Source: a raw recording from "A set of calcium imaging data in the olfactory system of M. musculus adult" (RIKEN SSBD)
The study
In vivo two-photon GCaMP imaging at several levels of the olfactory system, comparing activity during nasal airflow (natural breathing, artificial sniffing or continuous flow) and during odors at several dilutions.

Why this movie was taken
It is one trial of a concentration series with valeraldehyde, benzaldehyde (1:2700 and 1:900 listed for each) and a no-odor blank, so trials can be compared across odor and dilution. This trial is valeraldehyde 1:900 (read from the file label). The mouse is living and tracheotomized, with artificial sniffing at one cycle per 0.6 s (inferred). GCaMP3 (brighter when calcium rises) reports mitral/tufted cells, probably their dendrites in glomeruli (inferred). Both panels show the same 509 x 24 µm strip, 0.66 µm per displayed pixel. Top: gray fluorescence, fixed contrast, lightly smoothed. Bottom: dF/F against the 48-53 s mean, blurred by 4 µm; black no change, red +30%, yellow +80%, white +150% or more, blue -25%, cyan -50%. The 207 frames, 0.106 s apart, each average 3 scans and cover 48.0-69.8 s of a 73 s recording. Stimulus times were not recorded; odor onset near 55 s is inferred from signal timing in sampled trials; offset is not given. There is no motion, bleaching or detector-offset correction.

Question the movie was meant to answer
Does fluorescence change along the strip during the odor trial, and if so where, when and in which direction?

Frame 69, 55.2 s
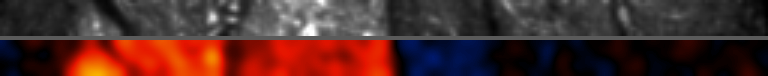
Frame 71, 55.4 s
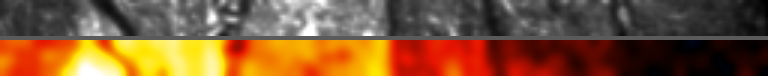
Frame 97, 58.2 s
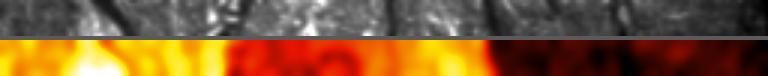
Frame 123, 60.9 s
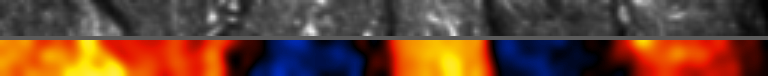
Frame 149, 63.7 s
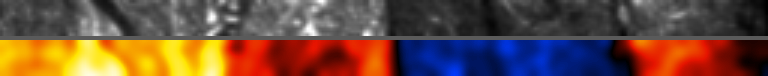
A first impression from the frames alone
The brightest glomerulus may hold a sustained odor response masked by an airflow-switch suppression that lifts at offset. The movie shows excitation (about 60%) fading to near or below baseline by 60-61.6 s. It then jumps to about 35% by 62.3 s and wanes over several seconds. My notes record that in the blank trial this glomerulus drops about 30% from 55.5 s and rebounds from 61.3 s, with similar timing. Inference: the apparent adaptation and late reactivation could be one slowly decaying odor drive plus a roughly 30-40% suppression tied to the air switch. In that case dF/F during the odor understates the response, and the 'off response' is an unmasking. The blank rebound also overshoots and wanes, so a simple sum may be incomplete.

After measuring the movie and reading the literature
Late odor rebound is not simple air-switch unmasking
In a mouse smelling strong valeraldehyde, the brightest glomerulus (a relay unit of the olfactory bulb) fades during the odor and brightens again when it ends, but comparison with one no-odor trial and three other odor trials argues against a steady response hidden by an air-switch effect.

The brightest glomerulus does what the first reader saw. With valeraldehyde 1:900 it brightens by 85% (gray-panel scale), fades to baseline by 61.5 s, climbs to +43% at 62.7 s and wanes. In the blank it darkens by nearly half from 55.5 s, starts recovering before the pulse ends, jumps above baseline at 61.5 s and wanes. Could processing have produced this? Each frame averages three scans, far shorter than these changes; whole-sniff averaging and four bin offsets give the same steps. Drift, duplicate frames and saturation are negligible. The strip is one narrow plane from one trial, and the display black level inflates percentages.

The decisive experiments cannot be run: there are no repeated blanks, valve records or receptor-neuron recordings. The available test goes against simple masking. Subtracting the blank sniff by sniff leaves 0.29 at 60.9 s, -0.21 at 61.5 s and +0.13 at 62.7 s, a break and recovery. Delaying the blank by 0.3 s or more reduces or removes that dip, but a shortfall remains and the other trials still fail. In three of three other odor trials the remainder collapses at offset, and a freely scaled blank term takes the wrong sign. The blank's near-loss of sniff modulation appears in none of four odor trials.

Across strong responses, collapse followed by an offset rise occurs in 4 of 10 glomerulus-odor pairs at 1:900 and 0 of 9 at 1:2700. Two of the four lie in glomeruli without an upward blank step, so unmasking of the visible blank effect cannot explain them; one of these is dim at rest, and a floor could hide suppression. Dose-dependent adaptation with recovery at offset is the simplest reading, and is inference.

Several measurements limit that reading. Six of ten strong responses at 1:900 lack the pattern, including the glomerulus next door, which holds 87% of a large response and then falls. The two other rebounding glomeruli do step up in the blank, and there a scaled blank term improves the fit in the valeraldehyde 1:900 trial. Small bumps at the lower dose also fit partial release. A mixture is therefore open. Pairs share trials, and the blank's baseline state differs from the odor trials.

Adaptation during sustained odor and OFF responses are known in the mouse bulb; the closest paper on high-concentration adaptation could not be opened. The practical lesson is modest: a blank here is not a flat zero, and should be neither ignored nor simply subtracted.

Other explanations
1) Steady or slowly decaying odor drive plus additive air-switch suppression (the first reader's): about 8%. Against: blank-subtracted G2 reads 0.37 (60.3 s), 0.29 (60.9), -0.21 (61.5), -0.02 (62.1), +0.13 (62.7), +0.15 (63.9); dip and recovery survive all four bin offsets and blank lags of -0.3 to +0.12 s. In 3 of 3 other odor trials the G2 remainder collapses at offset (e.g. benzaldehyde 1:900 +0.50, -0.14, -0.36). A freely scaled blank term gets weights of -0.06, -0.42 and -0.33 in those trials, the wrong sign. The blank's near-loss of sniff modulation appears in 0 of 4 odor trials. For: with a 0.3 s lag the dip shrinks to near zero, and with 0.6-0.75 s it is gone, but a shortfall of about 0.2 from the decay remains and the other trials still fail; G3 in the same movie falls from about 61.3 s, when blank G2 rises, making a full-sniff lag unlikely. In valeraldehyde 1:900 alone a scaled blank term helps somewhat (weights 0.56 in G2, 0.61 in G1; residual SD 0.102 from 0.124, and 0.126 from 0.149), yet leaves about three times the baseline SD in G2. From 62.7 s the G2 remainder does lie near the fitted decay (deviation -0.07 to 0).
2) Multiplicative gain suppression: about 4%. Ratio to blank also dips: 1.38, 0.82, 0.99, 1.10, 1.12.
3) Mixed: adaptation recovery plus partial release from switch inhibition in G2 and G1: about 20%, not excluded. For: the scaled term above, and small bumps near 62.7 s with 1:2700 in G2 (rise 0.08, baseline excursion 0.05) and G1 (a check ROI traces, a check plot).
4) Motion, focus, saturation, splice: under 3%; neighbours change in opposite directions in the same frames.
The blank suppression itself could be lateral inhibition, loss of a background odor, or a flow change; untested. G4 and G5 baselines differ between blank and valeraldehyde trials, so the blank is not state-matched.

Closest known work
Nearest opened: PMC4585128 (Ogg 2015), passages read: glomerular GCaMP2 habituation after a 30 s odor in anesthetized mice, attributed to the periphery; it reports that Lecoq 2009 found fast peripheral adaptation during high-concentration odor in rats. Same: reduced bulb response under sustained odor. Differs: tests later pulses, no offset rise in the passages read. Left as new: only the dose-gated collapse and offset rise within single glomeruli, in 4 of 10 pairs.
PMC6666444 (Lecoq 2009): not openable; known through PMC4585128 only.
PMC3578271, passages read: OFF responses in juxtaglomerular cells and 2% of responding glomerular regions in mouse. Differs: not M/T GCaMP, and not shown to be dose-gated in an ON glomerulus.
PMC6397952, passages read: some M/T cells respond to concentration decrements. Differs: spikes, awake mice, single-sniff steps.
PMC11908152, passages read: non-monotonic M/T glomeruli explained by inhibition, stated not to be rapid adaptation.
PMC4672005, passages read: M/T adaptation resembles dilution; no offset rise in them. PMC8127944, passages read: no matching off response. PMC3098702 (Ghatpande and Reisert 2011): not openable, lead only.

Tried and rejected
Additive subtraction, ratio model, four bin offsets, blank lags of -0.3 to +0.75 s, exponential fits, freely scaled blank term. Fixed ROIs were rejected after registration showed 8-21 px offsets between trials. 'Strongly driven glomeruli adapt and rebound' was my first wording; the count in a check (6 of 10 exceptions at 1:900) forced a narrower one. The last call-20 lines (G0, benzaldehyde) were truncated and not used. Could not be run: interleaved repeated blanks, flow-matched switching, valve timing, receptor-neuron imaging.

